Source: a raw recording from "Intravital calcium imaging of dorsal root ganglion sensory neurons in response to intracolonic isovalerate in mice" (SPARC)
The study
The authors image the L6 dorsal root ganglion, exposed by laminectomy, in live isoflurane-anaesthetised NaV1.8-GCaMP6s mice. Isovalerate (200 µM) is given into the colon through a rectal catheter, with or without the 5-HT3 receptor antagonist alosetron 10 minutes before, to ask whether it affects sensory neuron activity and whether serotonin signalling is involved. Males and females were used.

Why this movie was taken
It is one of many recordings, collected to compare neuron activity at baseline and after isovalerate across animals. This mouse is in the isovalerate group, without alosetron; another file from it (Image1.tif) also exists. Grey is GCaMP6s in NaV1.8 neurons, brighter when calcium rises. Single confocal view, 469 frames, about 1 per second, 0 to about 475 s; 1.66 µm per pixel, 512 by 512 pixels. Lightly smoothed, gamma 0.7, one contrast for the whole movie, so brightness cannot be compared between movies. Movement is not corrected, so shifts in position or focus can look like brightness changes. The enema time and the protocol step covered are not recorded; the file may be uneventful.

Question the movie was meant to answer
Does the calcium signal of individual neurons in the ganglion change during the recording, and if so in which cells, when and for how long?

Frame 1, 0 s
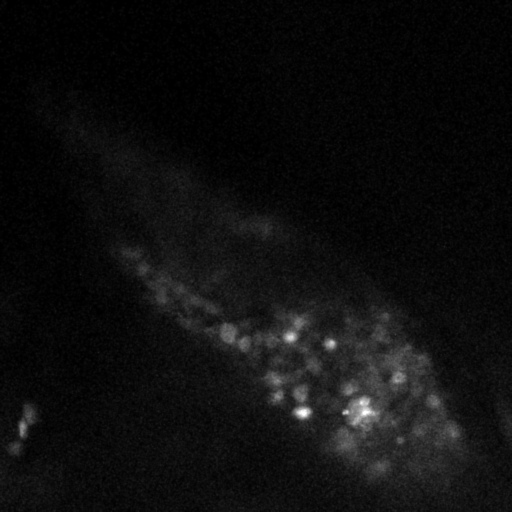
The L6 dorsal root ganglion houses the cell bodies of sensory neurons, each with one branch running to peripheral tissue and another to the spinal cord. Only some L6 neurons innervate the colon; most serve skin, muscle and other viscera. NaV1.8 marks mainly nociceptors, and GCaMP6s reports calcium entering the soma, largely through voltage-gated channels when spikes invade it. In the gut, isovalerate, a microbial fatty acid, is known to activate enterochromaffin cells, whose serotonin can excite afferent endings through 5-HT3 receptors. Any colonic drive should therefore appear here as calcium rises in a few scattered neurons.

At the start, most labelled somata are dim and packed into the ganglion's bulb, with a file of cells along one edge of the tapering nerve or root, where axons give only faint signal. Many are roughly 20–30 µm across, which fits small nociceptors. Three compact somata are already brighter than their neighbours, through either higher resting calcium or more indicator; one frame cannot separate these. A coarse, granular patch about 50 µm wide is brightest of all, perhaps a large or damaged neuron, overlapping cells or autofluorescent material. This frame is a reference state, not necessarily a pre-enema baseline, and shows no response yet.

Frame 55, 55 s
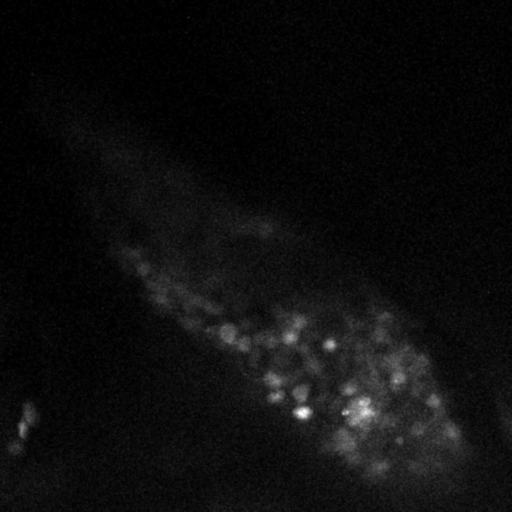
No neuron in the L6 ganglion shows a clear calcium transient in this first minute. A spike burst would typically lift GCaMP6s in one soma within a second or two and then let it decay over seconds, and no such abrupt rise appears in the sampled frames, though brief events between them could be missed. The brightest compact soma stays bright throughout, which fits sustained high calcium or abundant indicator rather than a passing burst.

The compact soma near the nerve end of the bulb dims gradually. Its calcium could be settling after earlier activity, but the granular patch also loses its sharpest bright points, while a small soma at the ganglion's edge looks broader and fuller and faint cells deeper in the bulb become easier to see. These mixed, gradual changes more likely reflect a slight focal shift as the tissue settles. There is no evidence yet of colonic drive.

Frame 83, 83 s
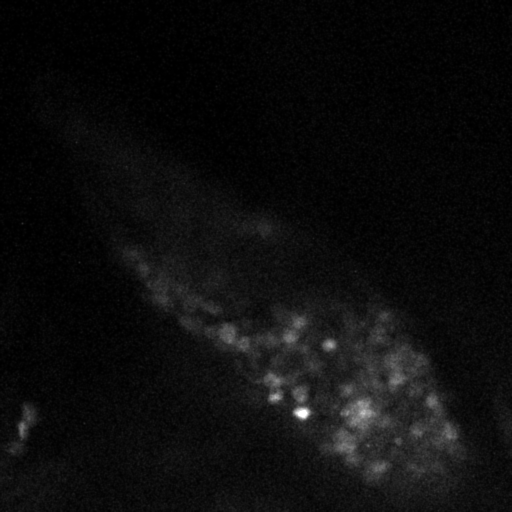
One neuron in the L6 ganglion has now fired, the first clear calcium transient of the recording. Its soma, roughly 17 µm across, sits at the bulb's margin beyond the granular patch. Its signal rises in small steps from about 66 s, jumps to a peak at 77 s and is nearly back down by 84 s, while the neighbours keep their outlines. Small steps leading to a sharp peak fit irregular spikes that gather into a burst, each adding calcium through voltage-gated channels. In other in vivo work, one spike's GCaMP6s signal in these neurons fades with a time constant near 0.7 s (PMC5898788), so about 15 s of raised signal needs repeated firing. Spontaneous spikes and an input from its own target tissue are both possible; nothing shows that the target is the colon.

The other changes are slow. The brightest compact soma becomes slightly more intense and more sharply bounded, the granular patch gives up its bright points over tens of seconds, and cells just beyond it become a little clearer. Such gradual changes of opposite sign in neighbouring cells, with the tissue moving by a few micrometres, favour focal drift. The remaining labelled neurons hold a steady dim signal, consistent with nociceptors that are largely quiet without strong input.

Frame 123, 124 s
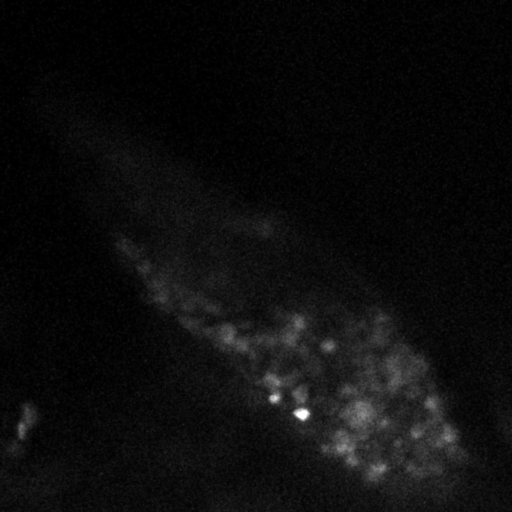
Two more L6 neurons raise their calcium in this interval, far apart and in different ways. Where the edge file meets the bulb, a soma that was already visible brightens by more than half within a second at 109 s and is back down by about 113 s, which fits a very short spike burst. At the nerve end of the file, a faint soma about 19 µm across rises abruptly at 112–113 s and is still up and fluctuating at 124 s, which needs continued firing. The two cells lie about 260 µm apart, so contact cannot have passed activity between them. Separate inputs or spontaneous firing would explain them; a colonic source is not shown.

Elsewhere the changes are slow and of opposite sign. The small soma near the brightest cell becomes rounder and more intense, the compact soma nearer the middle of the bulb softens, and the granular patch smooths into a dimmer mass about 50 µm wide. Different depths of the ganglion are probably passing through focus, and a small sudden shift of the tissue near 122–125 s speeds this up. Weak calcium changes in these cells could be hidden by it.

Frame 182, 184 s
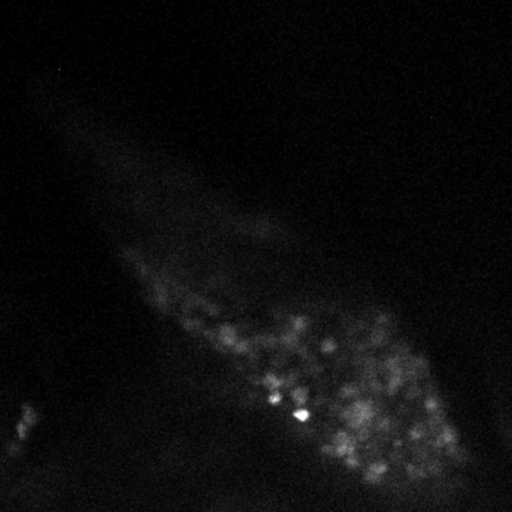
The neuron at the nerve end of the edge file finishes its activity, and the ganglion then falls quiet. Its calcium stays up until about 132 s, reaches baseline by about 140 s, rises again more weakly around 143–152 s and is gone by 155 s. Two bouts over some 40 s fit a spike train that stutters and stops. No other soma shows a rise and decay, and after 155 s none does until the interval ends. Because the tissue moves much less after its small shift near 124 s, this is firm evidence of quiet in the cells that are in focus, although weak or out-of-focus events could be missed.

The brightest soma keeps its angular outline and high signal. Three minutes without decay favours abundant indicator or chronically raised calcium, perhaps in a stressed cell, over a response to a stimulus; its core is at the display's ceiling, which hides small changes. The large rounded mass becomes slightly more diffuse, probably from residual focal drift. With the enema time unknown, this quiet cannot be read as a failure to respond to isovalerate.

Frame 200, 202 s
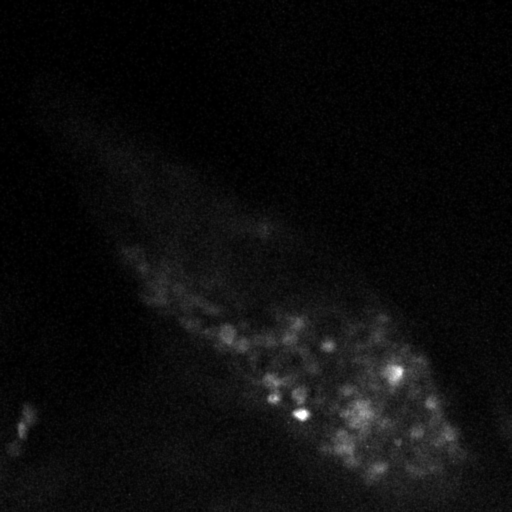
Two neurons in the L6 ganglion become active in this interval. The small cell at the bulb's margin beyond the granular patch, which fired at 77 s, fires again: its calcium rises from 190 s, peaks at 194 s and falls by about 197 s. That recurrence shows that this cell is repeatedly driven or repeatedly fires by itself.

A second soma, near the outer edge of the bulb and away from the persistently bright cells, is lost in haze until 199 s, starts to rise by 200 s and is still climbing at 202 s. It is about 22 µm across and will serve as the reference cell here, called the first responder. Its neighbours keep their positions and nearly the same signal, so a focal shift is unlikely. A rise over a few seconds fits a train of spikes invading the soma and opening voltage-gated calcium channels, with GCaMP6s reporting the sum; the spike number cannot be read from it.

The two cells lie about 150 µm apart and start within ten seconds of each other. That could be chance, or an input reaching both receptive fields. Colonic drive by isovalerate is possible, but neither the cells' targets nor the enema time is known.

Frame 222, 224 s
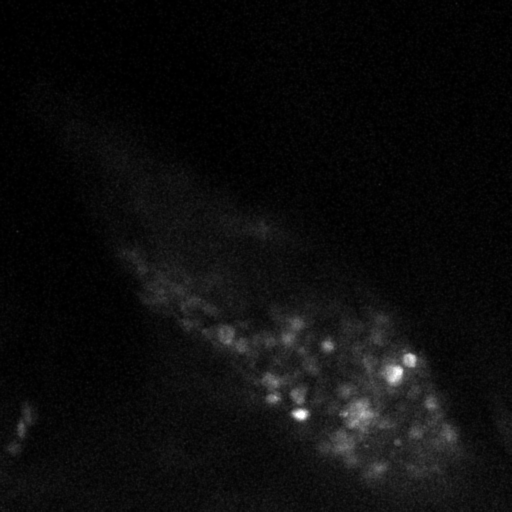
The L6 ganglion enters its busiest period, with five neurons active within about 15 s of one another. The first responder reaches its peak at 205 s and stays high with dips and recoveries, so it is probably still firing. A soma about 20 µm across, touching its outer side, rises within a second at 206 s, fluctuates, falls nearly to baseline at 221 s and jumps up again by 224 s. A third neuron on the inner side rises weakly at 209 s, then strongly from 213 s to a peak at 219 s, and is nearly gone by 224 s. In the edge file, some 350–400 µm away, one soma fires two short bursts at 213 and 220 s, and another near the nerve end of the file is raised from 213 to 222 s.

In other in vivo work a single spike's GCaMP6s signal in these neurons decays with a time constant near 0.7 s (PMC5898788), so the longer episodes need repeated spikes. Gap-junction coupling through satellite glia is known to link neighbouring ganglion neurons, more so after injury or inflammation (PMC9916822), and might help recruit the three touching or near cells. It cannot readily explain cells at the far end starting in the same seconds, which points to an input shared by several receptive fields. Its source, colonic or other, is not shown.

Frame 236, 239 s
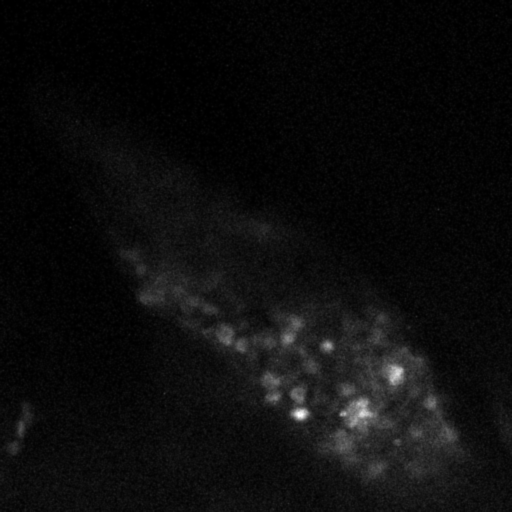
The second responder ends its activity while the first, touching it, continues. The outer soma's second bout is at its height at 224 s, falls from about 228 s and is lost in haze by about 234 s. A decline over several seconds fits firing that thinned and stopped, with pumps and buffers then clearing calcium. Its two bouts span about 29 s, far longer than one burst, so it fired repeatedly.

The first responder stays high 37 s after its rise, with small dips and recoveries that favour continued firing over slow clearance alone. The neuron near the nerve end of the edge file, which had gone quiet at about 223 s, becomes active again at 227 s and is still raised at 239 s. Different endings in two touching cells, and renewed firing in a distant one, argue against a single coupling mechanism setting the whole time course, though a common input could still start them.

The granular patch regains its bright points gradually, probably as focus drifts back. No new neuron joins, and colonic drive remains unproven.

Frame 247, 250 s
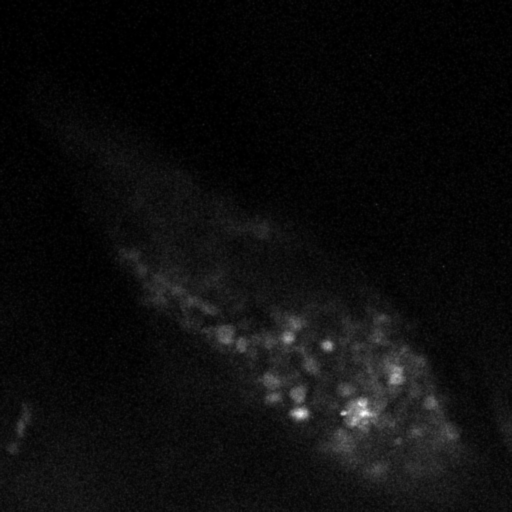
The first responder is now losing calcium, more slowly than its neighbour did. Its soma is still strongly bright at 242 s, weakens from about 244 s and by 250 s has fallen to less than half, a dimmer, mottled body still above the surrounding haze 48 s after it appeared. The second responder fell into haze within about six seconds, so this slower decline probably reflects firing that is thinning out rather than stopping at once. A large calcium load, cleared slowly by pumps and mitochondria, would look similar. The neuron near the nerve end of the edge file also stops, returning to its resting signal by about 245 s.

Focus is still shifting, since the granular patch keeps sharpening into distinct bright points and the edge file looks crisper, so drift may add to the dimming. Most nearby small somata keep their outlines and signal, however, which favours a real calcium fall in this cell. No new neuron joins. Activity is therefore subsiding cell by cell across the ganglion, and its link to the colon remains untested.

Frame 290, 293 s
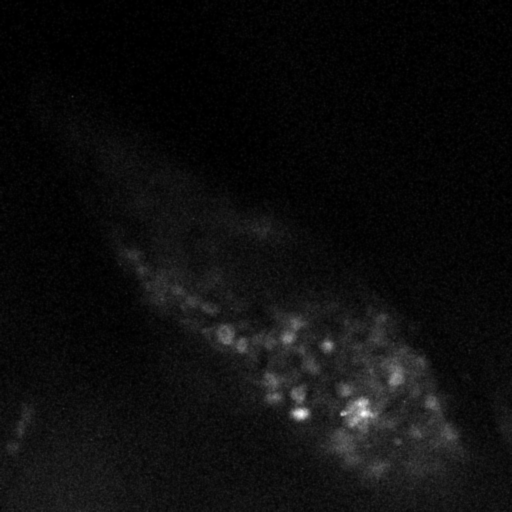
The first responder fires again twice in this interval, while the rest of the L6 ganglion is quiet. Its calcium settles on a plateau by 253 s, then doubles between 259 and 262 s, stays high to about 267 s and falls back by 274 s. A smaller rise at 278 s decays within six seconds. Rises this abrupt followed by slower falls fit new spike bursts, so the cell had paused rather than stopped. Nearby somata do not change with it, which rules out focus for these steps.

Between and after the bursts its signal stays near 1.7 times what it was before 200 s at a similar focal depth. Sparse firing or slowly cleared calcium would both do this. A soma in the edge file shows a brighter rim around a dim centre. GCaMP6s normally stays out of the nucleus, so this probably marks a section through the nucleus in a cell with intact compartments, not a calcium change. The second responder stays in haze and no neuron joins, so the renewed activity does not spread, and any colonic link remains unproven.

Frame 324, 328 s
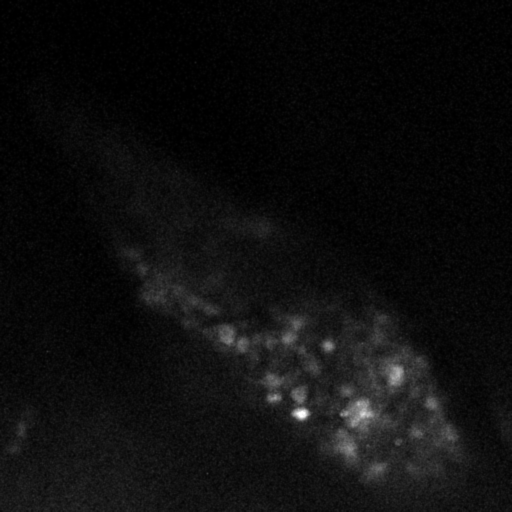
Activity in the L6 ganglion resumes in several cells. At the bulb's margin, a small soma fires briefly at 295–299 s. Right beside it, the cell beyond the granular patch that fired at 77 and 194 s gives its strongest response yet: its calcium jumps within two seconds at 314–316 s, dips, peaks again at 320 s, returns by about 325 s and starts a smaller rise at 327 s. Closely spaced peaks fit separate bursts, with calcium only partly cleared between them. It lies about 150 µm from the first responder, so contact between those two cannot explain the activity.

The first responder also rises again from 322 s in an uneven climb, and a faint deeper soma between the edge file and the nerve brightens for a few seconds at 320 s. The neuron near the nerve end of the file begins to rise at 326 s. Several separated cells again start within about fifteen seconds, as they did after 200 s, which suggests an input reaching many of them at once. The granular patch softens as focus drifts, but drift cannot produce such abrupt, single-cell steps. Spontaneous firing and peripheral input both remain possible, and the colonic link is still untested.

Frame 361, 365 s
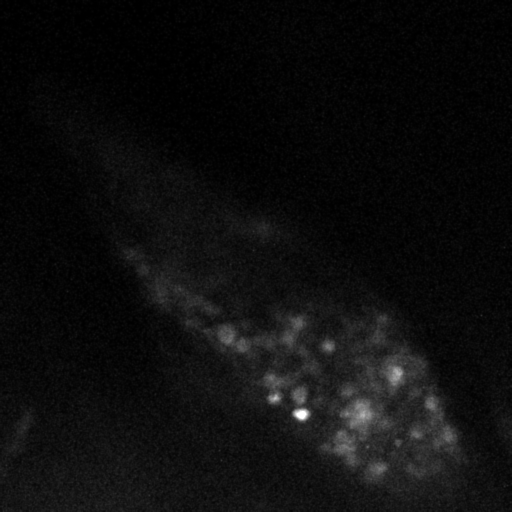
The L6 ganglion's first responder runs through a second long episode while distant neurons give short bursts. Its calcium dips at about 331–333 s, jumps back within a second at 334 s, stays high to about 358 s and has fallen to roughly half by 365 s. The plateau nearly matches the first episode's, so firing was again sustained, and calcium began to clear as it ended.

The cell beyond the granular patch gives a last small rise at 327–333 s and the neuron near the nerve end of the edge file stops by about 337 s. Where the file meets the bulb, the soma that fired at 109 s doubles its signal within a second at 338 s and then decays over several seconds. Further along the file, the soma that burst at 213 and 220 s fires again: it climbs from 343 s, peaks twice at 351 and 354 s and is back by about 360 s. It lies about 350 µm from the first responder, so direct contact cannot link the two.

The granular patch softens as focus drifts. Activity is thus staggered but recurrent in the same few cells, which fits repeated input to particular receptive fields or cells that are intrinsically prone to burst. A colonic origin remains unproven.

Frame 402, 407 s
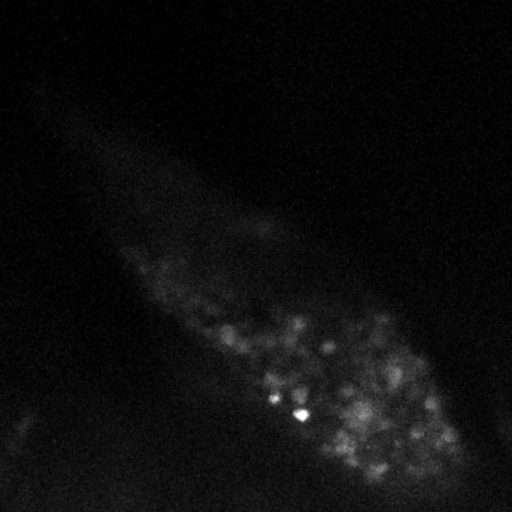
The first responder's second episode ends, and two other L6 neurons fire briefly. Its calcium finishes its main fall by about 371 s, holds a low plateau until about 395 s and then sinks slowly. The fast part fits firing that stopped; the slow tail fits lingering calcium being cleared, or sparse spikes, with focal drift adding to it.

Beside the junction of the edge file and the bulb, a faint soma brightens within a second at 367 s and decays by about 370 s. On the first responder's inner side, a soma about 18 µm across rises sharply at 386–387 s and is mostly down by 391 s. It sits about 20 µm from the third neuron seen at 219 s, one cell width away, so it is probably a different neuron. In the same second a diffuse glow rises at the bulb's far end, probably a neuron above or below the focal plane. Two cells far apart firing together may share an input, though one coincidence is weak evidence.

The granular patch grows more diffuse and paired somata in the edge file blur, while the small soma near the brightest cell becomes more compact and intense. Those opposite, gradual changes are focal rather than calcium changes. Nothing here identifies the colon as the source.

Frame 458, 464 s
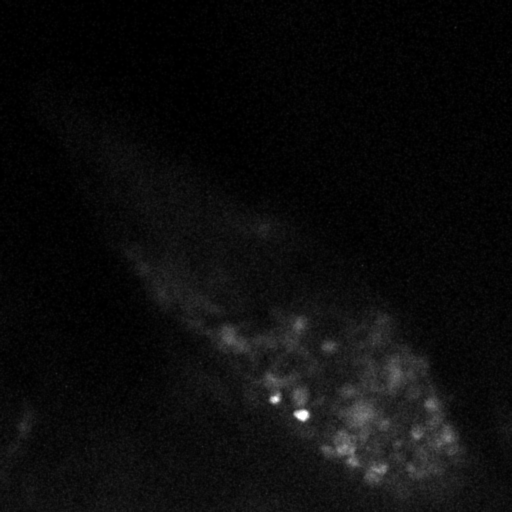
The L6 ganglion is nearly silent, and the first responder's leftover calcium signal continues to sink. The decline is smooth, with no step and no new burst, which fits slow clearance by pumps and mitochondria after firing has stopped. At 464 s the soma is a faint, blurred body, but still brighter than it was at about 157 s in a closely matching focal plane. The cell has therefore not fully returned to its state before the first episode.

The small neuron beyond the granular patch shows weak flickers lasting a few seconds at about 409–415, 443 and 457 s. These are confined to that one soma, so occasional spikes are likely, but they are close to the size of motion effects and remain uncertain. Focal drift continues: the granular patch softens while small somata toward the bulb's far end become better defined. The persistently bright cells stay bright, again unlike a passing response.

Activity has thus come and gone in a small set of neurons, several of them repeatedly. Without the enema time or the cells' targets, neither a response to isovalerate nor its absence can be inferred.

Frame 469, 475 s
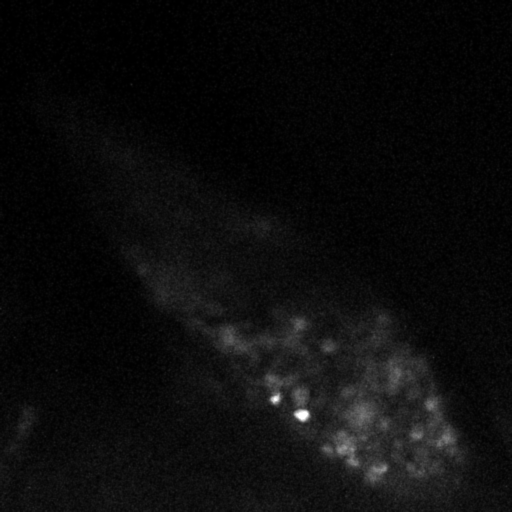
The L6 ganglion's neurons stay quiet over these last seconds, with no new calcium transient. The first responder remains a faint body just above the haze, still somewhat brighter than before its first episode at a similar depth, which fits slowly clearing calcium. The granular patch softens slightly, probably from focus, and the persistently bright cells do not decay.

Over the whole recording, about a dozen neurons showed calcium transients, starting with a small cell at the bulb's margin at 66–77 s. Two cells in the edge file fired at 109–155 s. Activity was densest from 200 to 245 s, when five neurons in different parts of the ganglion overlapped, and returned from 314 to 360 s in much the same cells. The first responder had two long episodes with two short bursts between them. Grouped onsets in separated cells that then recur fit an input arriving more than once, though spontaneous bursting is not excluded. Separating these would need the stimulus times and identification of the colonic neurons; whether serotonin is involved cannot be judged from this file.

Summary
L6 sensory neurons carry signals from skin, muscle and viscera to the spinal cord. When spikes invade a soma, calcium enters and GCaMP6s in NaV1.8 neurons, mainly nociceptors, reports it. Most labelled neurons stayed quiet, but about a dozen fired. A small cell at the bulb's margin fired at 66–84 s, again at 190–197 s and most strongly at 314–325 s. Two cells in the edge file were active between 109 and 155 s. From 200 s a soma near the bulb's outer edge, the first responder, stayed high for over 40 s; a touching neighbour fired two bouts at 206–234 s, an inner neighbour at 209–224 s, and two distant edge-file cells between 213 and 245 s. The first responder burst again at 259 and 278 s and had a second long episode from 322 to about 371 s, while other cells fired briefly. Single-cell bursts followed at 367 and 387 s. The tissue also moved slowly through focus, out and back and out again, so the gradual changes in the granular patch and the persistently bright cells were largely focal.

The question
Yes: individual neurons changed, at known times. Rises were abrupt, confined to single somata and unlike the slow focal drift. Most lasted seconds; the first responder's lasted over 40 s and about 50 s, and its signal at the end was still above its level before 200 s in a matching plane. The weakest events, including flickers of the margin cell after 400 s, are uncertain. In the other recording from this mouse, what appear to be the same six neurons fire again at similar frame numbers: the margin cell near 66, 190 and 313, the first responder from about 200 and again near 320. Overlap this close is unlikely by chance. It suggests an input or procedure timed alike in both recordings rather than purely spontaneous firing. Whether that was the enema, distension, catheter movement or something else is not recorded, so isovalerate's role cannot be judged, nor serotonin's.

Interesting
The same neurons firing at matching times in two recordings suggests a stable set of cells answering a repeated event, perhaps colonic filling. Confidence in the match is fairly high, in the cause low. Logged stimulus times, a vehicle enema, retrograde colonic tracing and a local nerve block would test it.

Three neighbouring neurons became active within about ten seconds after 200 s. Coupling through gap junctions and satellite glia is known in mouse ganglia and grows after injury or inflammation (PMC9916822), and could help recruit them. Distant edge-file cells starting at 213 s and the separate endings favour shared input instead. Confidence in coupling is low; faster imaging with a gap-junction blocker would test it.

The compact soma near the nerve end of the bulb is about a quarter dimmer near 265 s than at 0 s, at similar focus. Its calcium may have settled after surgical stress, but another compact soma dims by about a fifth, so bleaching or imperfect focus matching is at least as likely. Volumetric imaging with a calcium-insensitive reference dye would separate these.

